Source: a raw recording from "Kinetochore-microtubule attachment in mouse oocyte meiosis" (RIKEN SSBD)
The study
The authors examine how the stability of kinetochore-microtubule attachments is regulated during meiosis I in mouse oocytes, considering bivalent stretching, Aurora B/C kinases and PP2A-B56 phosphatase.

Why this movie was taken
It is one of a set of oocytes expressing mNeonGreen-Nsl1, PP2A-B56ε-mNeonGreen or PP2A-B56ε-mNeonGreen-Nsl1; which one this oocyte had is not recorded. Nsl1 is a kinetochore protein, so the Nsl1-B56ε fusion was presumably made to place the phosphatase at kinetochores. Left panel: confocal fluorescence, a maximum projection of 17 planes 1.5 µm apart, green for the fusion, magenta for H2B-mCherry (chromosomes). Right panel: transmitted light, middle plane only. 90 frames, about 10 min apart, 0 to 891.7 min; 0.068 µm per pixel, field 30 µm. The meiotic stage at time 0 is not recorded. Projection hides depth. Jumps of the whole field are probably microscope re-centring. Images are smoothed, gamma 0.8, with one fixed contrast per channel for this movie, so a weak channel may show mostly background; bleaching is uncorrected. Nobody selected this recording for its content, so it may be uneventful.

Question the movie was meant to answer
Where is the green fusion over time, and how do the chromosomes behave in an oocyte expressing it?

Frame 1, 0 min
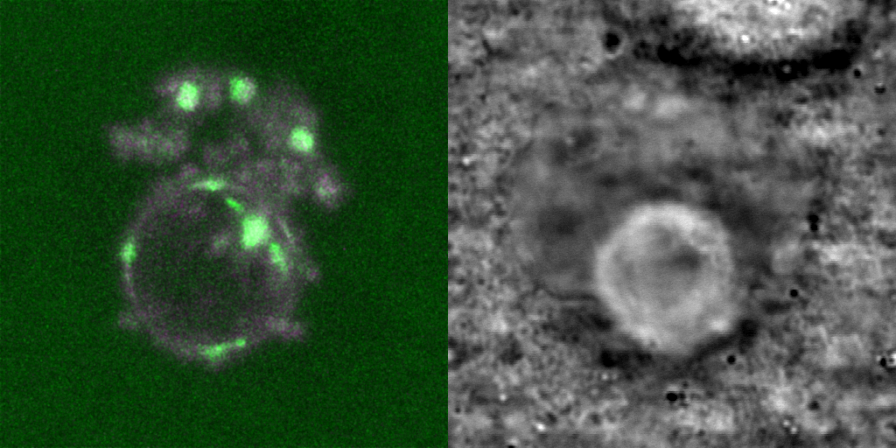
This mouse oocyte is still in prophase I, with its large nucleus, the germinal vesicle, apparently intact. Transmitted light shows a smooth, granule-free nuclear area about 20 µm wide in the granular cytoplasm, holding one big round nucleolus. H2B-mCherry chromatin forms a thin shell around that nucleolus and diffuse clumps beside it; no condensed, separate bivalents are visible. A chromatin-ringed nucleolus is typical of fully grown oocytes able to resume meiosis.

The green fusion is concentrated in about nine chromatin-associated patches, some flattened on the nucleolar surface and some in the clumps. Mouse oocytes have 40 chromosomes whose centromeres cluster in chromocentres, so these patches are probably grouped centromeres. That fits a construct carrying Nsl1, part of the kinetochore's Mis12 complex, but B56ε alone is not excluded.

Normally the envelope breaks down, 20 bivalents condense, a spindle assembles and kinetochores capture microtubules. Aurora B/C phosphorylates kinetochore proteins and destabilises attachments; PP2A-B56 opposes this, and stretched bivalents hold more stable attachments. Anaphase I then separates homologues and a polar body forms. If the fusion places phosphatase at kinetochores, the test is whether attachments stabilise too early, disturbing alignment or segregation. Nothing here can show that yet, because no spindle attachments are expected before envelope breakdown.

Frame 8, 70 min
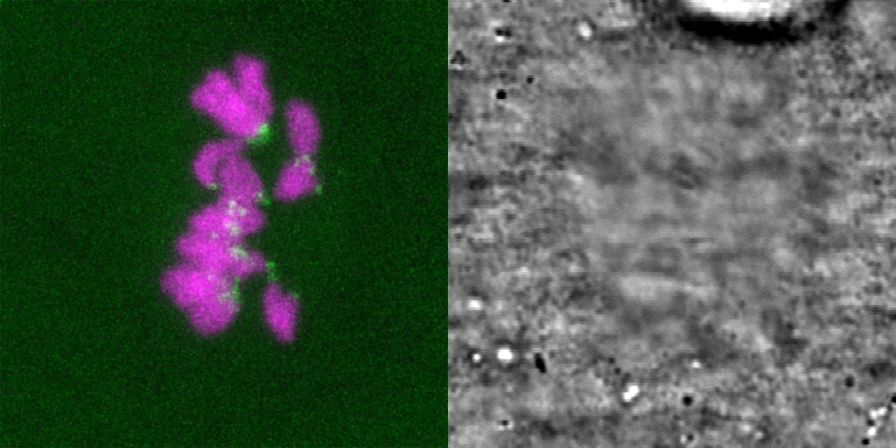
The oocyte has resumed meiosis: its germinal vesicle broke down between 40 and 50 min, when the nuclear outline and nucleolus vanished together, presumably driven by Cdk1. The fusion reported the change first. At 40 min the nuclear outline was still visible and the nucleolus only slightly misshapen, yet the fusion had filled the whole nucleus: the nucleoplasm, slightly dimmer than the cytoplasm until 30 min, was now clearly brighter, and the chromatin brighter still. Because the nuclear level exceeded the cytoplasmic one, import or retention inside the nucleus is more likely than leakage through the envelope alone. A haze on and around the chromatin lingered at 50 min and was gone by 60.

The chromatin drew into a narrower mass, and by 70 min it had condensed into thick bodies, some separate, probably bivalents. Packing of histone probably explains much of the stronger H2B-mCherry signal, though continued expression could add to it.

The large centromere patches have resolved into small paired or grouped dots, as expected when chromocentres disperse into individual kinetochores. Many dots now lie along the inner edges of the chromosomes, facing the gap between them. Early microtubules may be gathering kinetochores there, but no microtubules are labelled and attachment stability cannot be judged.

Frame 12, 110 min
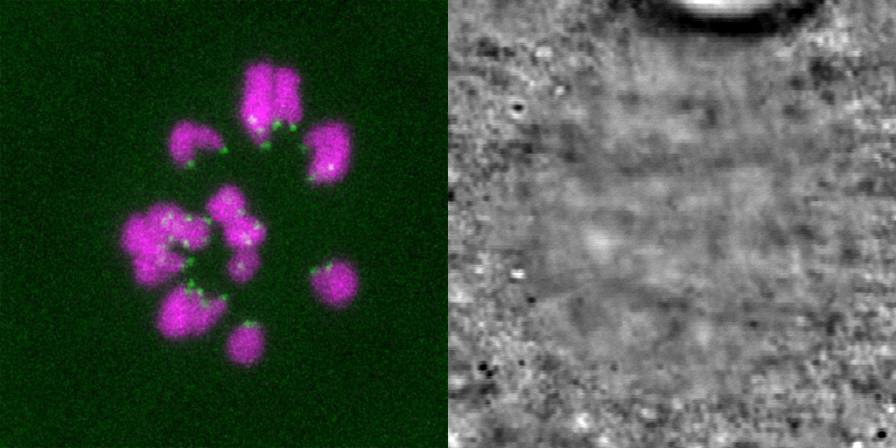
The condensed bivalents are being spread into an open ring with their kinetochores pointing inward. Over these 40 minutes the elongated mass loosened gradually, without a sudden jump: several bodies stand apart around a chromosome-poor centre, though a cluster remains on one side. Fusion dots sit mainly on the centre-facing tips while the arms splay outward. In other mouse oocytes, chromosomes at this stage lie on the surface of a microtubule ball, arms pushed out and kinetochores inward, before forming a belt around the spindle. That is probably happening here, which strengthens the earlier guess about microtubules, still unlabelled.

One V-shaped body carries a dot at each tip, as expected for a bivalent whose two telocentric homologues are joined along their arms. Both dots face inward rather than being pulled to opposite sides, so this bivalent shows no sign of bipolar stretching.

The fusion remains on kinetochores as discrete dots, without returning to the arms. No premature alignment is visible, but attachment stability cannot be read from this.

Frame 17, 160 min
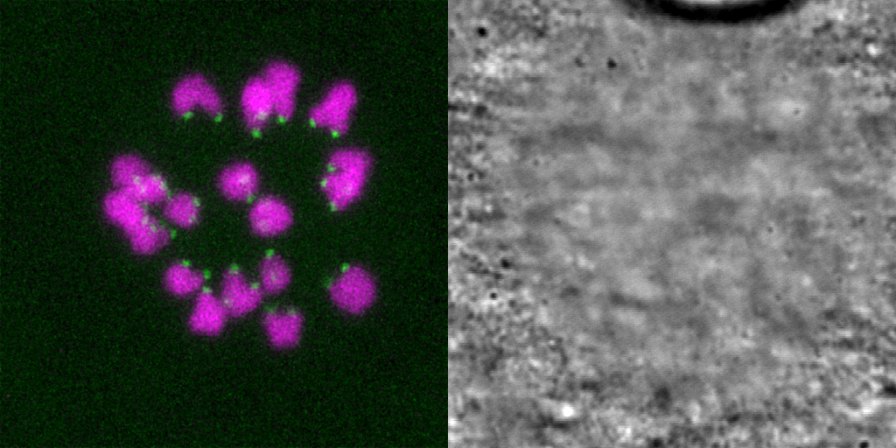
The oocyte is still individualizing its bivalents, probably by pushing them apart over a growing, still unlabelled microtubule ball. Between 110 and 130 min the three joined bodies near the centre came apart, and the two clusters on one side then loosened stepwise. By 160 min most bivalents stand alone, although one clump persists. The array became rounder, about 18 by 19 µm instead of 16 by 20, so this was mostly rearrangement rather than overall expansion. The two bodies over the middle probably sit on the near or far face of the ball, flattened into view by the projection.

Several bivalents now show two fusion dots side by side on their inward face, with the joined arms bent outward. Homologous kinetochores are therefore not visibly pulled in opposite directions, and there is no belt or plate yet. In other mouse oocytes, spindle elongation and stretching follow this stage. The fusion stays at kinetochores, so whatever it carries has not visibly produced early stretching or alignment.

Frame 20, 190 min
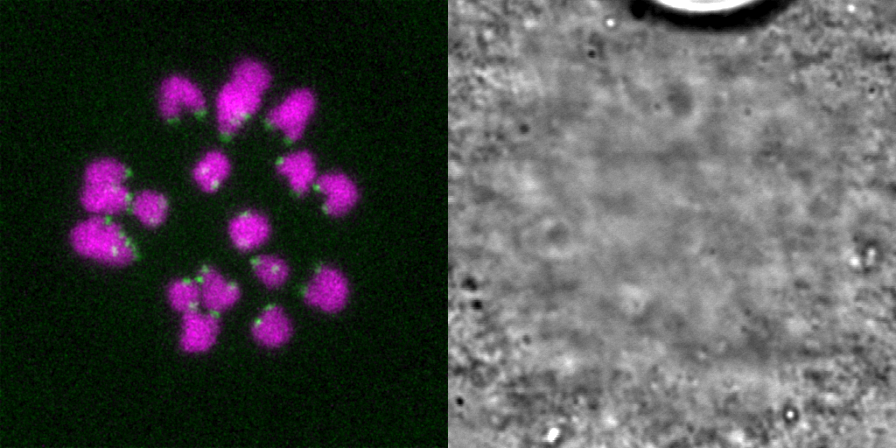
The oocyte is finishing individualizing its bivalents without yet orienting them on a spindle axis. The large body on one flank began to open at 180 min and by 190 min had resolved into two bivalents, each with fusion dots. The persistent clump opposite split into two bodies by 180 min. About 16 bodies are now distinguishable; 20 bivalents are expected, and the largest bodies, one with several dots, probably still hold two each. The two bodies over the middle drifted apart, while the array widened only slightly, to about 19 by 20 µm. Sliding over the surface of a microtubule ball would explain this, and the granule-poor cytoplasm around the chromosomes is compatible with one.

Fusion dots remain on kinetochores and still mostly face the centre. The V-shaped bivalent keeps its shape with both tips inward, and no bivalent is clearly elongated between opposed kinetochores. Biorientation is therefore not evident, and no belt or plate has formed.

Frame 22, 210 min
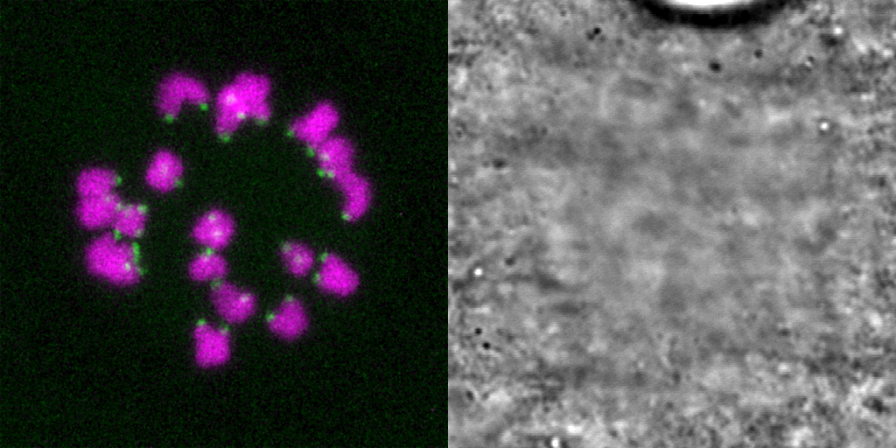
The oocyte is still moving whole bivalents around, most likely over the surface of a microtubule ball, and no plate has formed. Bodies over the middle moved most: one slid about 3 µm toward the left flank, mainly before 200 min, its neighbour followed more slowly, and a smaller one moved the opposite way after 200 min. Because they diverged while many rim bivalents barely moved, this is not whole-array drift. The lower trio opened into a loose chain, and three bivalents on the right flank drew into a continuous arc.

The array stayed about 20 µm across, but a larger chromosome-free area now lies inside it. Chromosomes may be collecting into an early belt seen nearly end-on, though several bodies remain in the interior.

Fusion dots stay on kinetochores. The V-shaped bivalent has opened slightly, its dots now about 2.4 rather than 2 µm apart, but both tips still face inward, so bipolar stretching remains unproven.

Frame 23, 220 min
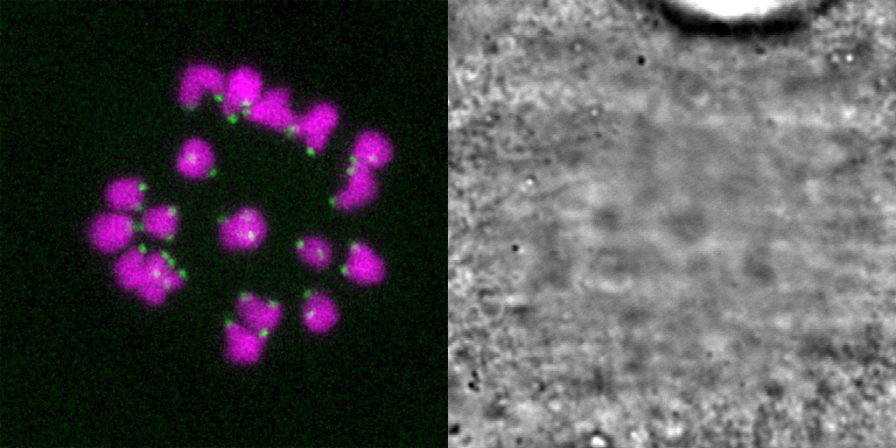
The oocyte keeps rearranging whole bivalents, probably over a microtubule ball, without yet committing them to one axis. The array has moved nearly 2 µm sideways, but the droplet seen in transmitted light moved the same way, so that is mostly field or oocyte drift, not chromosome transport.

Allowing for drift, the clump on the top rim spread into two neighbouring bodies, while the end bivalent of the right-hand arc left its two partners and approached them. Bivalents are thus still exchanging neighbours, which argues against the arc being a settled belt. The loose chain also broke: its lower two bodies drew together, and its small middle link probably now overlaps the central bivalent, which appears larger and carries three fusion dots.

The array remains about 20 µm wide, with chromosomes still inside it. Most fusion dots stay on inward-facing kinetochores; one tip of the V-shaped bivalent no longer shows a clear dot, probably because of rotation or overlap. Neither alignment nor bipolar stretching is evident.

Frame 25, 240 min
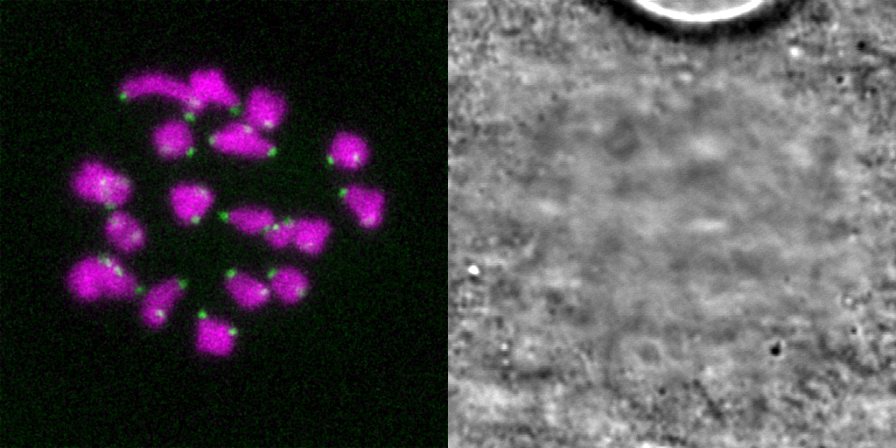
The oocyte's bivalents are starting to be pulled at both ends, the first good evidence of bipolar stretching. The V-shaped bivalent opened mainly before 230 min into a long, shallow arc, thinner and dimmer along its arms. One fusion dot caps its outer tip, while its other end now meets a neighbour; allowing for that overlap, its ends are roughly 5 µm apart, against 2.4 µm between its dots before. Unfolding alone could account for part of this.

By 240 min, a bivalent newly resolved from the upper clump spans about 4 µm between dots at opposite ends, and one beside the central bivalent is similarly drawn out, its inner dot leading the chromatin. Microtubules, still unlabelled, are probably pulling homologous kinetochores apart. These three lie roughly parallel, hinting at a common spindle axis, but one lower bivalent is oblique and others stay compact.

After allowing for about 2 µm of field drift, the array remains about 20 µm across, with no plate. The fusion stays at kinetochores; stretching does not itself show that attachments are correct or stable.

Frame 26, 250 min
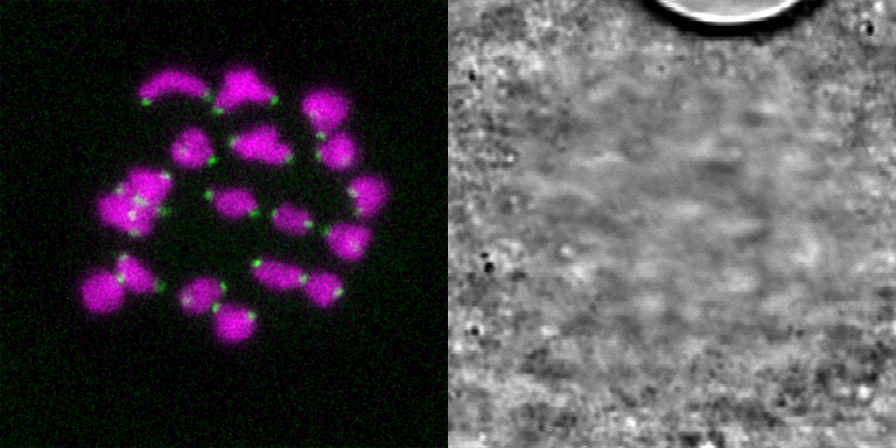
The oocyte is extending bipolar pulling to more bivalents along roughly one axis, but has not begun gathering them into a plate. The arched bivalent has parted from its neighbour and now shows a fusion dot at each tip, about 4 µm apart; the earlier 5 µm estimate was probably inflated by overlap. Two more upper bivalents each span about 4 µm between end dots. A lower bivalent lengthened from about 2.5 to 3.2 µm between dots while turning nearer the common axis, which simple unfolding explains less well. Unlabelled microtubules from opposite spindle sides are probably pulling the homologous kinetochores.

Whole bivalents still travel. After allowing for field drift, the central three-body chain seems to have opened into separate bivalents, while the former central bivalent probably joined the left-flank clump, which now carries about six dots. Identities are uncertain across 10 minutes.

The array remains about 20 µm wide, so bipolar stretching is preceding alignment here. The fusion stays at kinetochores, including those apparently under tension.

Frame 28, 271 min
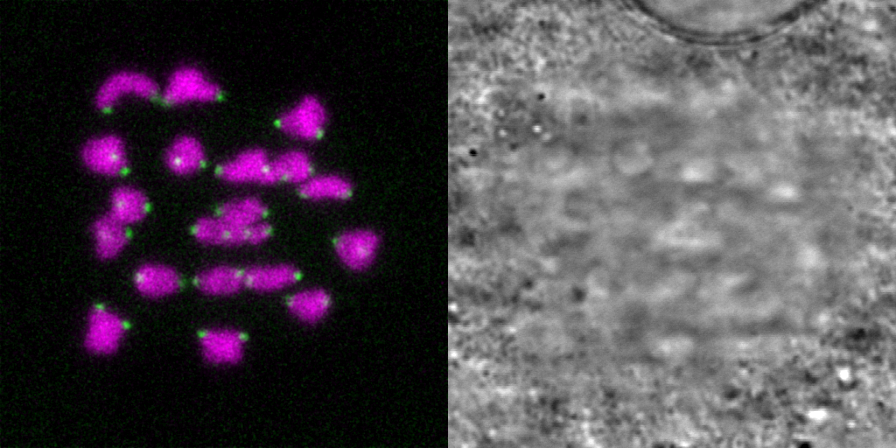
The oocyte is bringing its bivalents onto a shared spindle axis before collecting them into a plate. The lower bivalent that was tilted at 250 min now lies almost along this axis, about 3.6 µm between its fusion dots. Neighbours in the lower row and centre also carry dots at opposite ends, so bipolar pulling has probably spread. Faint parallel streaks in the granule-poor cytoplasm fit a spindle organising along that axis.

The left-flank clump released one bivalent by 260 min. By 271 min two bodies remained there and the centre had gained a third, probably from the clump. About 20 bodies can now be counted, so individualization looks essentially complete.

Coordination is uneven: the lower-left bivalent remains compact and oblique, and top and bottom bivalents bow outward with kinetochores inward, probably around the spindle surface. The array still spans about 20 µm. The fusion stays at kinetochores; bipolar pulling is not yet producing congression.

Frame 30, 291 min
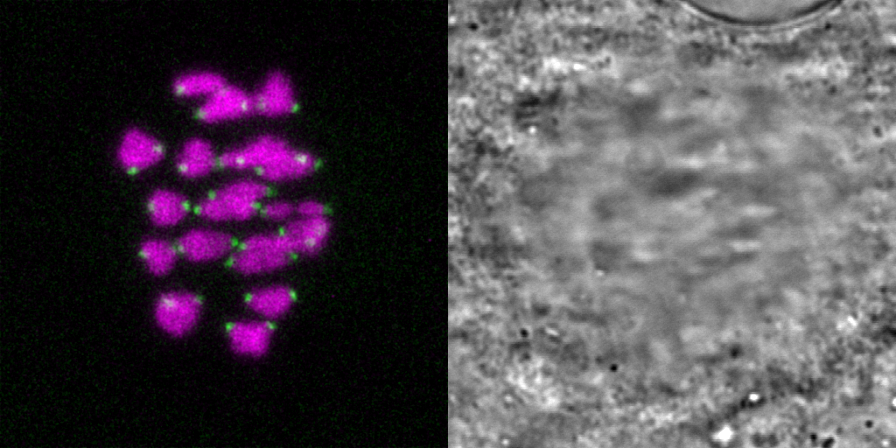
The oocyte has begun congression, drawing bivalents from both spindle sides toward its middle. The array narrowed along the spindle axis from about 20 to 14 µm while staying about 19 µm across it. The bivalents moved at different times: the lower-left one moved inward mainly before 281 min, about 5 µm in all relative to central bivalents, whereas the outliers on both flanks came in by roughly 3 µm mostly afterwards. Such convergence from opposite sides argues against drift or simple tilting, and suggests that motors and unlabelled microtubules are transporting them.

Most central bivalents carry fusion dots at opposite ends along the axis, consistent with biorientation. The upper-left one still has its dots on adjacent faces, so it moves inward without clear end-to-end stretching. One small, dim bivalent lengthened from about 3.5 to 4.4 µm between dots after 281 min, with little chromatin between its halves: it is either strongly stretched or losing the link between homologues.

The fusion remains at kinetochores, and no tight plate has formed.

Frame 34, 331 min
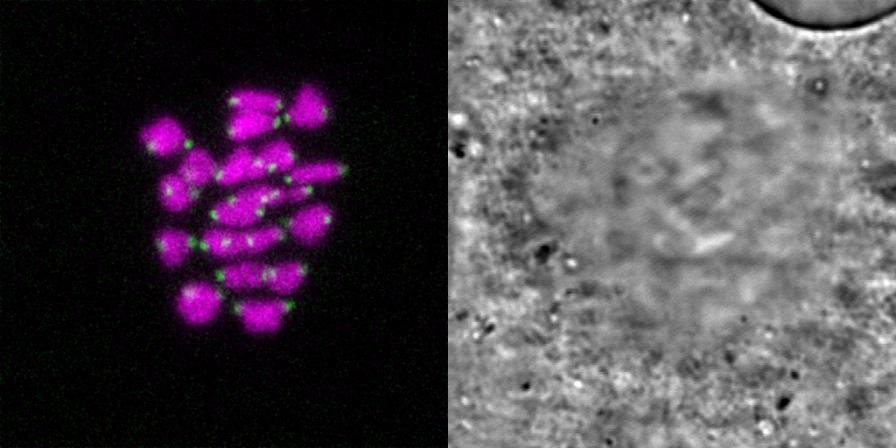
The oocyte's congression has paused: bivalents are tightening into a narrower bundle without moving closer to the spindle equator. Over 40 minutes the array shrank gradually across the spindle from about 19 to 17 µm, but stayed about 14 µm along it. The left-flank column remains off-centre, and one drawn-out bivalent, about 3.8 µm between dots, now protrudes on the right. Opposing pulls are probably unbalanced, or attachments are still being remade.

Orientation improves meanwhile. Two top bivalents now lie parallel to the axis, about 3 µm between end dots, and the upper-left one has turned its dots nearer the axis although its chromatin still bulges outward.

The small dim bivalent shortened from 4.4 to roughly 3 µm, with chromatin still between its ends; this favours fluctuating stretch or tilt over the loss of linkage considered earlier.

The fusion stays at kinetochores. Nearly five hours after envelope breakdown no tight plate exists, but slow alignment is also normal in mouse oocytes, so the construct cannot be blamed.

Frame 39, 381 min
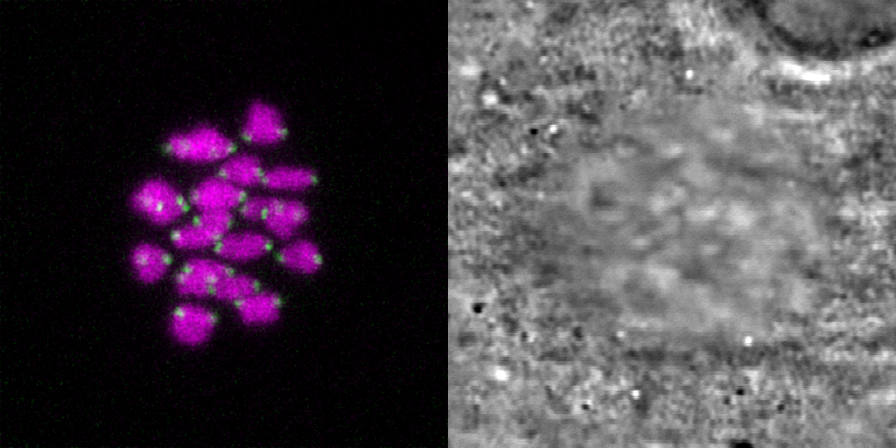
The oocyte holds its bivalents under bipolar pull but still shuffles them rather than settling them into a plate. The array narrowed slightly along the spindle axis, from about 14 to 13 µm, mostly by 341 min, then only fluctuated; its width stayed near 16.5 µm.

Movement goes both ways. The lower-left bivalent joined the central rows by 351 min, and the one protruding on the right drew level with its neighbours by 381. Meanwhile, a lower-right bivalent moved outward by 361 min and stayed there, with dots at both ends. Bipolar pulling therefore does not guarantee an equatorial position; uneven forces or attachments being remade could explain this.

Between 361 and 381 min the common axis of the bivalents turned by roughly 15°, so the spindle probably swivelled as a unit. Fewer bodies are now distinct, and overlap in projection is the likely reason.

The fusion remains on kinetochores. Five and a half hours after envelope breakdown, the homologues show no sign of anaphase separation.

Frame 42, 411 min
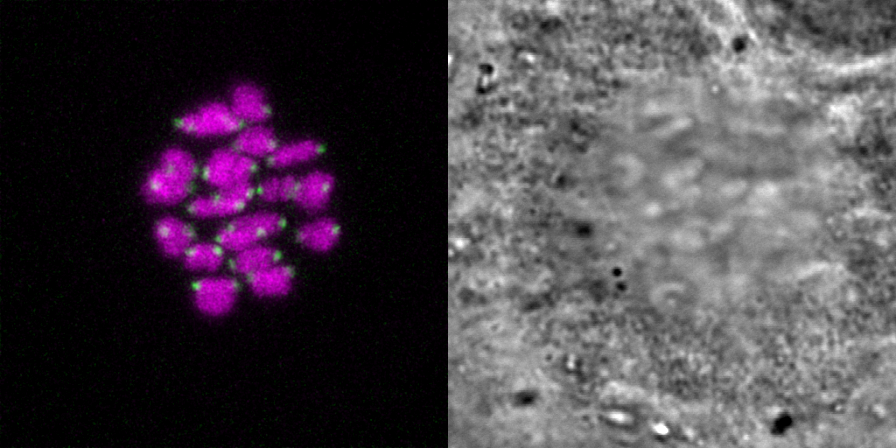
The oocyte keeps its bivalents under opposed pulling, still unevenly spread along the spindle, while the whole spindle probably rocks. The shared bivalent axis swung back by roughly 15°, undoing most of the turn seen by 381 min, and neighbouring rows turned together, so this looks like one mechanical unit moving back and forth. Oocyte rotation could also contribute.

The array remains about 13 µm along this axis and 16 µm across. The left-flank pair and the lower-right outlier stay off-centre, although the outlier has fusion dots at opposite ends. One upper-right bivalent holds about 3.5 µm between dots as it turns, consistent with sustained stretch. The top and bottom bivalents keep their kinetochores inward and chromatin bulging outward, probably around the spindle surface.

Bodies at the upper left and left flank briefly resolved into pairs at 391 min, then overlapped again, supporting projection as the reason for the low count. The fusion stays at kinetochores, and about six hours after envelope breakdown no homologue separation is visible. This uneven spread does not reveal whether attachments are abnormally stable.

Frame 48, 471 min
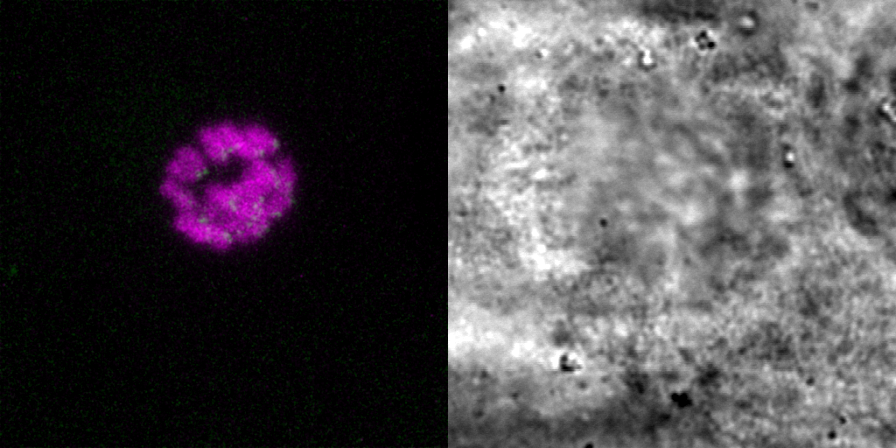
The oocyte has entered anaphase I, dissolving the links between homologues, most likely through separase cutting arm cohesin after APC/C activation. Until 441 min the bivalents stayed joined while their common axis rocked the other way again, by roughly 20-30° and mostly in the last ten minutes. By 451 min more than 20 smaller bodies had appeared, several with two close fusion dots on one face, as expected for separated homologues with sister kinetochores kept together. No tight plate came first: the bivalents were still spread over about 13 µm along the axis, about 6.7 hours after envelope breakdown. Sister oocytes of this set also entered anaphase from arrays of roughly 11-14 µm, so the spread itself does not mark this oocyte as abnormal.

By 461 min only about a dozen bodies were distinguishable, and by 471 min the chromosomes had packed into a ring about 9 µm wide, probably one segregated set seen nearly end-on. The other set could be beneath it or outside the imaged volume, especially as the field jumped; equal segregation and polar body formation remain unproven.

The fusion dots weaken by 471 min, through kinetochore loss, bleaching or greater depth.

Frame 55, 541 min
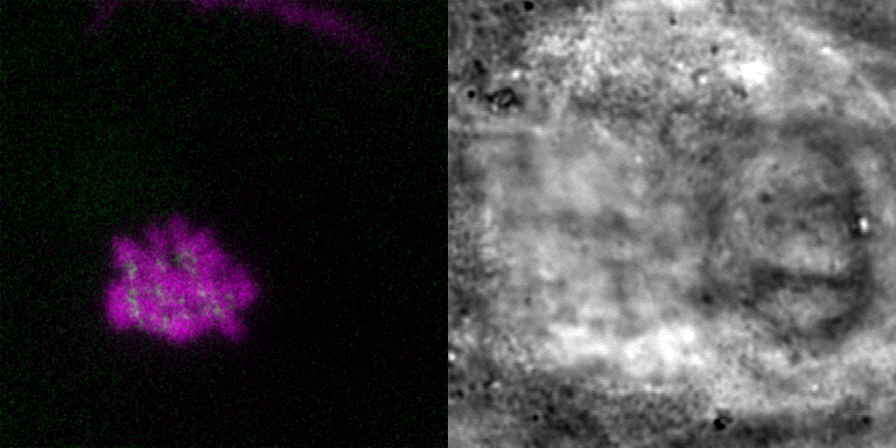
The oocyte is holding one segregated chromosome set condensed and beginning to loosen it, the expected passage into meiosis II without rebuilding a nucleus or replicating DNA. The ring's centre filled in by 491 min, giving a compact disc about 8 µm wide. From 501 min it spread gradually to about 10 by 8 µm, and by 541 min rounded chromosome arms protrude from its rim. Microtubules of a new spindle, unlabelled here, are probably starting to push chromosomes apart, although the cluster turning in view could also widen it.

The fusion dots sharpen again by 531-541 min, mostly inside the mass while arms point outward. Kinetochores therefore kept or reloaded the fusion; bleaching alone cannot explain the earlier weakening, whereas depth or dense packing could.

No second chromosome set appears, so polar body formation is unconfirmed. The faint smooth H2B-mCherry arc seen at 541 min seems to follow a cell boundary, not chromosomes. The round body beside the set contains no visible chromatin and is probably the droplet, out of focus.

